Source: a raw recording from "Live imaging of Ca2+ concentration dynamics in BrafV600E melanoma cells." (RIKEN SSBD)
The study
The authors ask what triggers Ca2+ transients in mouse tumour cells, which they use as a proxy for prostaglandin E2 secretion. They combine intravital imaging of tumours, cultured cells given thromboxane receptor agonists, and whole-mouse bioluminescence.

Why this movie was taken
It is one of a set of intravital recordings covering different genotypes and conditions. This one shows a subcutaneous tumour of parental BrafV600E melanoma cells on day 14 after implantation, later than the study's usual 3-5 days, seen through a skin flap in an anaesthetised mouse. No stimulus or drug is recorded. Green is GCaMP6s, expressed by the tumour cells and brighter when cytosolic Ca2+ rises; steady brightness can also reflect expression level or autofluorescence. Blue is second-harmonic signal, mainly collagen. Channel identities are inferred. Two-photon excitation at 930 nm, single optical plane, 0.828 µm per pixel (field about 424 µm wide). There are 31 frames, one every 60 s, over 30 min, so events shorter than a minute can be missed or appear in one frame only. Light smoothing, fixed contrast, no motion correction: shifts, streaks or doubled edges can come from animal movement or focus drift.

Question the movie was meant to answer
Do tumour cells show Ca2+ changes at this stage without a recorded stimulus and, if so, where, how often and for how long?

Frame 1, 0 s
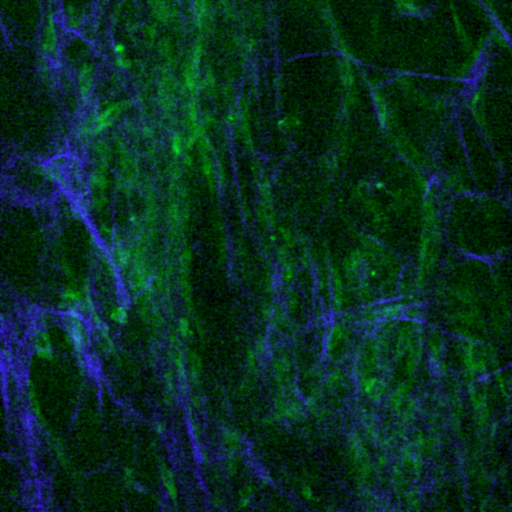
The system is a day-14 melanoma graft under the skin, where BrafV600E tumour cells share space with host collagen, vessels and probably fat. The tumour cells carry GCaMP6s, which brightens when cytosolic Ca2+ binds its calmodulin domain. In many cells, Gq-coupled receptors, the thromboxane receptor among them, raise Ca2+ by IP3-driven release from the ER. The rise can activate cytosolic phospholipase A2, which frees arachidonic acid for cyclooxygenases to make prostaglandin E2; this is why the authors read Ca2+ transients as a proxy for secretion. The recording asks whether such transients arise here without a recorded stimulus.

At the start, most of the tissue sits at a low, diffuse GCaMP-channel level, with no strongly lit cell or group of cells. Collagen forms thick bundles and thin strands that run mostly lengthwise and arch around dark, rounded spaces tens of micrometres across, possibly adipocytes or vessel lumens. Faint elongated profiles follow the fibres, and a few compact bodies stand out, including one about 13 µm wide at the end of a thick collagen bundle. These could be tumour cells with raised Ca2+ or high expression, or autofluorescent host cells such as macrophages. One frame cannot separate these; only a rise and fall over time would show signalling.

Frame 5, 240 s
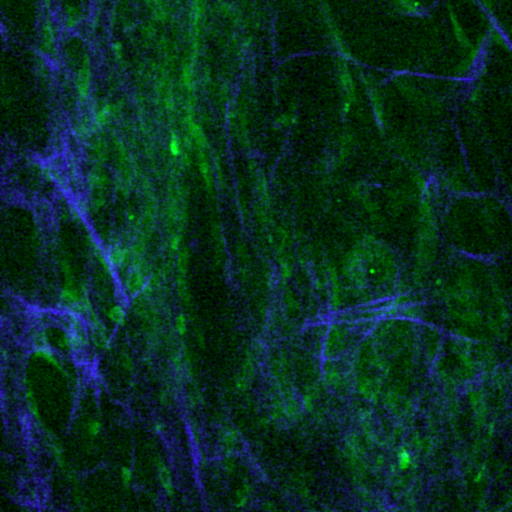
Single cells are now raising cytosolic Ca2+ without a recorded stimulus. Between 60 and 120 s, GCaMP6s brightens in an elongated cell along the edge of the dark lengthwise channel, both in its body and in a thin process. By 180 s only beaded segments remain, and by 240 s a faint spot, so this rise lasts about one to two minutes. Some 270 µm away, a compact cell lights up in the same interval but stays bright through 180 s and is only dimming at 240 s. Such differences could reflect how long ER release and Ca2+ entry outlast pumping by SERCA and the plasma membrane.

Neighbouring cells do not follow in sequence, so these look like isolated events rather than a wave. Nearby collagen stays in place, which makes focus drift an unlikely cause. A spindle-shaped cell farther up the channel brightens more gradually, possibly signalling too. The round body at the collagen bundle's end stays steady, which favours expression level or autofluorescence there.

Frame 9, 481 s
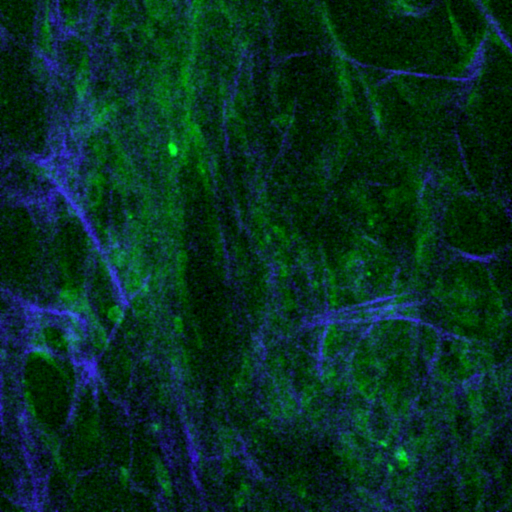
Separate cells keep firing brief Ca2+ transients, and one site along the channel now repeats. At 300 s GCaMP6s lights up two elongated cells about 100 µm apart, on opposite sides of the channel; both are back near baseline at 360 s. A thin cell on the rim of the oval dark space flashes at 360 s only. At 420 s the cell body and process along the channel edge brighten again, retracing the outline of the cell that fired near 120 s, and fade by 481 s. Single-frame events mean clearance within about two minutes, fast enough for store release followed by SERCA and plasma-membrane pumping.

The spindle-shaped cell farther up the channel stays bright and looks more compact, unaffected when a cell about 14 µm away fires. Sustained Ca2+ entry or injury could explain this. The distant compact cell has dimmed by 300 s and then holds a lower level, with small bright bodies now beside it, perhaps processes or fragments. Scattered sites without an advancing front still argue against a wave, though one-minute sampling could miss a fast one.

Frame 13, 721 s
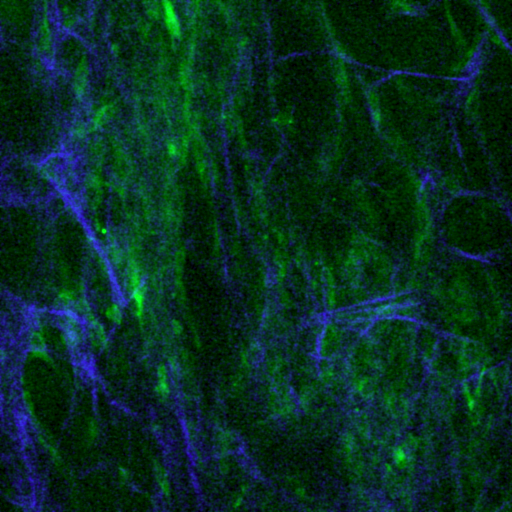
Individual cells now prove able to fire more than once. The most complete event is at 661 s, when GCaMP6s fills a bipolar cell beside the channel, body and both processes, over about 100 µm; by 721 s it is back near background. Its lower half overlies the cell lit on this side at 300 s, so it is probably the same cell firing again. Such cell-wide filling suggests that release spreads through the ER, perhaps by IP3 diffusion and Ca²⁺-induced release, before pumps clear it.

Across the channel, a thin process below the persistently bright spindle cell lights alone at 541 s, is dark at 601 s and lights again at 661 s, now continuous with the body of the channel-edge cell. That is this cell's third whole-cell flash, after 120 and 420 s, and 541 s looks like a release confined to its process. The spindle cell itself has dimmed by 661 s, which makes lethal injury less likely.

At 721 s, cells fire at sites more than 200 µm apart, one about 20 µm from the round body at the collagen bundle's end, which again does not respond. A branched process far across the tissue also lights for this frame only, while the collagen strand beside it holds still, so a brief Ca²⁺ rise fits better than drift.

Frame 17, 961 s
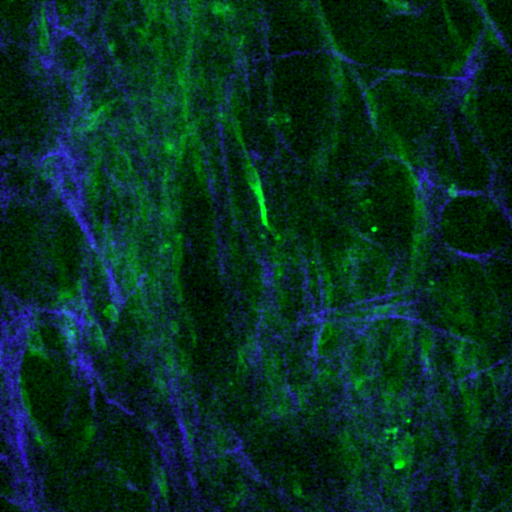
The same two cells flanking the channel fire again, still without a recorded stimulus. The cells lit at 721 s, including the one beside the round body, are near background by 781 s, when a different cell flashes by the dark space far across the tissue. At 901 s GCaMP6s fills the channel-edge cell, body and both processes, over about 100 µm, its fourth whole-cell flash after 120, 420 and 661 s. Gaps of four to five minutes suggest a recovery time, such as store refilling, before the next release.

By 961 s only a faint spot remains there, as the bipolar cell about 80 µm away across the channel lights up on the outline it filled at 661 s. The timing would permit a diffusing signal between them, such as a prostanoid or ATP, but no cell between lights up and the edge cell's flash at 420 s had no such follower, so chance is equally likely.

The distant compact cell, dim at 721 s, brightens again from 781 s, with the signal concentrated at one end, and small bright bodies cluster beside it by 901–961 s. Sustained Ca²⁺ overload with blebbing or fragmentation could explain this, as could an autofluorescent phagocyte; GCaMP6s alone cannot establish death.

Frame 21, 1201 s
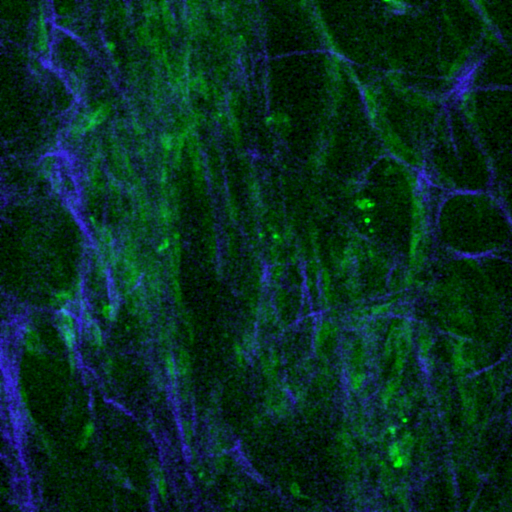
Brief Ca²⁺ transients continue, but more sparsely. The bipolar cell that was bright across the channel at 961 s is close to background by 1021 s. At 1081 s GCaMP6s lights the upper process of the channel-edge cell with little change in its body, as at 541 s, and a small spot on the rim of the oval dark space; both have faded by 1141 s. A rise limited to a process suggests that some releases fail to spread through the cell. No elongated cell is strongly lit at 1141 or 1201 s. Sparse, asynchronous firing could explain this lull without a tissue-wide change in drive.

A slower process occupies the rounded dark space far across the tissue. One bright body a few micrometres wide at 961 s becomes several by 1141 s, and by 1201 s a faint neighbour has become a bright, irregular cluster about 15 µm across. This gradual build-up differs from the transients and resembles the granular distant cell, which stays bright. A granule-laden phagocyte or fragments of a dying cell are plausible, but the collagen pattern also changes at 1141 s, so drift may have brought some bodies into focus.

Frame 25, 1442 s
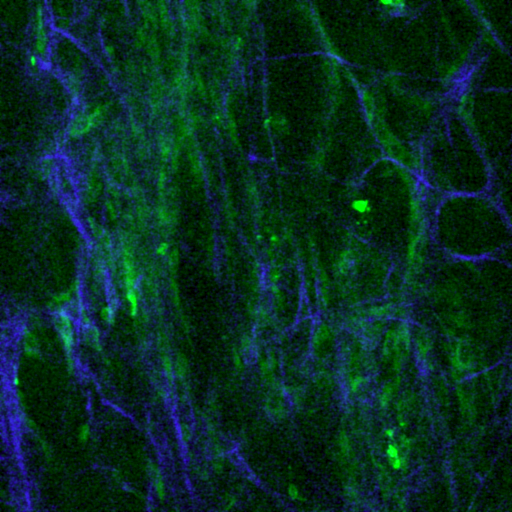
The lull ends, and tumour cells resume brief, separate Ca²⁺ transients, two of them at sites that fired before. At 1261 s GCaMP6s fills the channel-edge cell over about 65 µm; by 1321 s only the small spot seen there before the flash remains. Its whole-cell flashes now fall near 120, 420, 661, 901 and 1261 s, so gaps of four to six minutes separate them. This fairly even spacing fits a slow recovery step, such as store refilling or relief of IP3-receptor inhibition, that sets the earliest next release.

A thin cell nearer the collagen flashes at 1382 s only. At 1442 s an elongated cell about 90 µm from it lights up, on the outline of the cell that fired beside the round body at 721 s, so it too re-fires, after 12 minutes. A small spot on the oval space's rim is bright at 1321 s, absent at 1382 s and back at 1442 s, suggesting local re-firing in a process. Still no front links these sites.

In the far dark space, the granular cluster becomes one compact body about 14 µm across and stays bright as its satellites dim. Sustained Ca²⁺ in a rounding cell or a loaded phagocyte would fit, though focus drift may contribute.

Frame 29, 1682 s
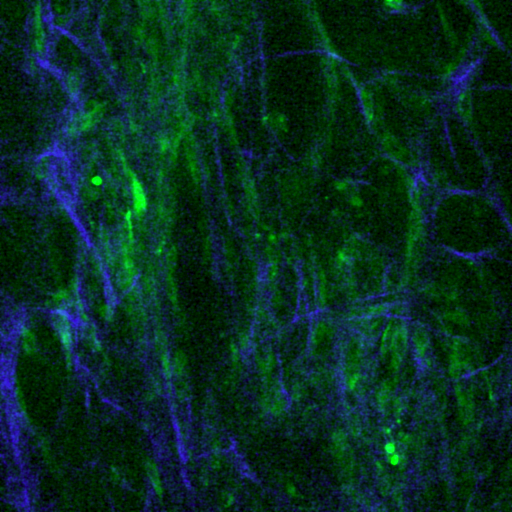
The repeating cells fire again, and one of them hints at coupling to a neighbour. The cell lit at 1442 s clears by 1502 s, when the spindle cell that fired at 300 s flashes again about 120 µm away, and a short cell lights beside the collagen. At 1562 s GCaMP6s fills the bipolar cell across the channel over about 110 µm, its fourth flash after 300, 661 and 961 s, while the channel-edge cell fires on the opposite side, about 80 µm away; both have largely cleared by 1622 s. These two also fired together at 661 s, but two matches among so many repeats are within chance.

A beaded process near the bipolar cell's tip then lights at 1622 s only. ATP, a prostanoid or direct contact could carry a signal between them, yet the process stayed dark after the earlier three flashes, which favours chance or an occasional link. At 1682 s a spindle cell, a thin process below it and a new round body about 8 µm wide light up.

The compact body in the far dark space fades from 1562 s. The nearby collagen shows no abrupt change then, so loss of its signal is possible, though slow focus drift could also remove it. The distant granular cell resolves into two rounded bodies with smaller ones alongside, which fits fragmentation, though a loaded phagocyte remains possible.

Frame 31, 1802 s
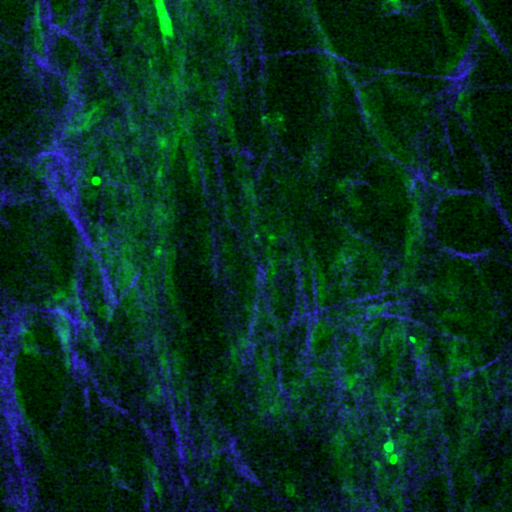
Separate cells still raise Ca²⁺ without a recorded stimulus as the movie ends, and their transients differ in length. The spindle cell and the process below it, lit at 1682 s, are back near background by 1742 s. By then GCaMP6s fills another elongated cell about 145 µm away along the same tract; it is still bright at 1802 s, so its end is not recorded. It matches the cell that lit there at 721 s and had cleared by 781 s, so one cell can make both short and longer rises; longer Ca²⁺ entry or repeated release could explain the difference. At 1742 s the lower process of the channel-edge cell also brightens weakly, without its body.

The 8 µm round body stays bright and unchanged in size, as do the two distant rounded bodies. Small new bright bodies on that side also last two frames. Cell fragments or autofluorescent phagocytes fit better than brief signalling, though focus drift remains possible.

Over 30 min, this day-14 tumour shows sparse transients without a resolved wave, mostly in elongated cells around the channel. Most are lit in one frame only, so they last less than two minutes and could be much shorter. At least five cells probably fire more than once, the channel-edge cell six times at intervals of four to six minutes. Prostaglandin E2 secretion remains an inference.

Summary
In this day-14 melanoma graft, tumour cells carrying GCaMP6s lie among host collagen and dark rounded spaces, possibly fat or vessels. Brief, cell-wide GCaMP6s flashes suggest Ca²⁺ release from ER stores, followed by clearance through SERCA and plasma-membrane pumps; the movie does not identify the source. No cell is strongly lit at 0 s. By 120 s, single elongated cells brighten, mostly around the dark lengthwise channel, usually for one frame. Some fill over about 100 µm (661, 901, 1562 s). Much of the activity comes from the same cells firing again: a channel-edge cell six times, the bipolar cell opposite it probably four times (300, 661, 961, 1562 s), and three others twice each. Firing thins at 1141–1201 s and resumes at 1261 s. A last cell is still bright at 1802 s.

A second population behaves differently. A distant compact cell lights by 120 s, dims from 300 s, brightens again from 781 s, becomes granular and resolves into two round bodies late in the movie. A cluster in the far dark space builds up until 1442 s, then fades from 1562 s. These could be dying cells, their fragments or loaded phagocytes, and focus drift may contribute.

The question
Largely answered for where and how often, less so for duration. Ca²⁺ changes do occur without a recorded stimulus: the same cells light, go dark and light again on the same outline while nearby collagen remains recognisable. They arise in scattered elongated cells, mainly around the channel. Usually none to a few cells are lit per frame. Repeats are four to six minutes apart in the channel-edge cell, five to ten in the bipolar cell, and 12 to 20 in the others. Most events occupy one frame, so they last under two minutes; in an untreated recording of the same tumour type sampled every 6 s, flashes typically last 35–80 s. The spindle cell bright at 481 s stayed lit for minutes. No wave is resolved. Sampling once a minute in one plane may miss events. Anaesthesia or the flap surgery may have triggered some. Prostaglandin E2 was not measured, and in cultured kidney epithelium only about a tenth of spontaneous transients led to detectable release (PMC10945702).

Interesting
1. The channel-edge cell fires near 120, 420, 661, 901, 1261 and 1562 s, with gaps of 240–360 s, more even than random timing would usually give. Its processes light without the body at 541, 1081 and weakly at 1742 s. Slow recovery of stores or receptors could set the pace; in models of IP3-driven spiking, the recovery timescale sets how regular the intervals are (PMC10754692). Confidence is high for repetition, moderate for regularity. Faster volumetric imaging, with phospholipase C or SERCA inhibitors, would test this.

2. Round, persistently bright bodies appear late: two from the distant granular cell and an 8 µm body first lit at 1682 s. They could mark Ca²⁺ overload and fragmentation, or engulfed tumour material. Confidence is low. An annexin V or caspase reporter, a macrophage label and a Ca²⁺-insensitive tumour reporter would separate these.

3. Cells near each other sometimes fire close in time. The channel-edge and bipolar cells light together at 661 and 1562 s, and a beaded process near the bipolar cell's tip lights at 1622 s. Two coincidences are expected by chance about one time in six, and the beads stayed dark after the bipolar cell's earlier flashes. Confidence in coupling is low. Longer, faster recordings, then blocking purinergic or thromboxane receptors, would test it.

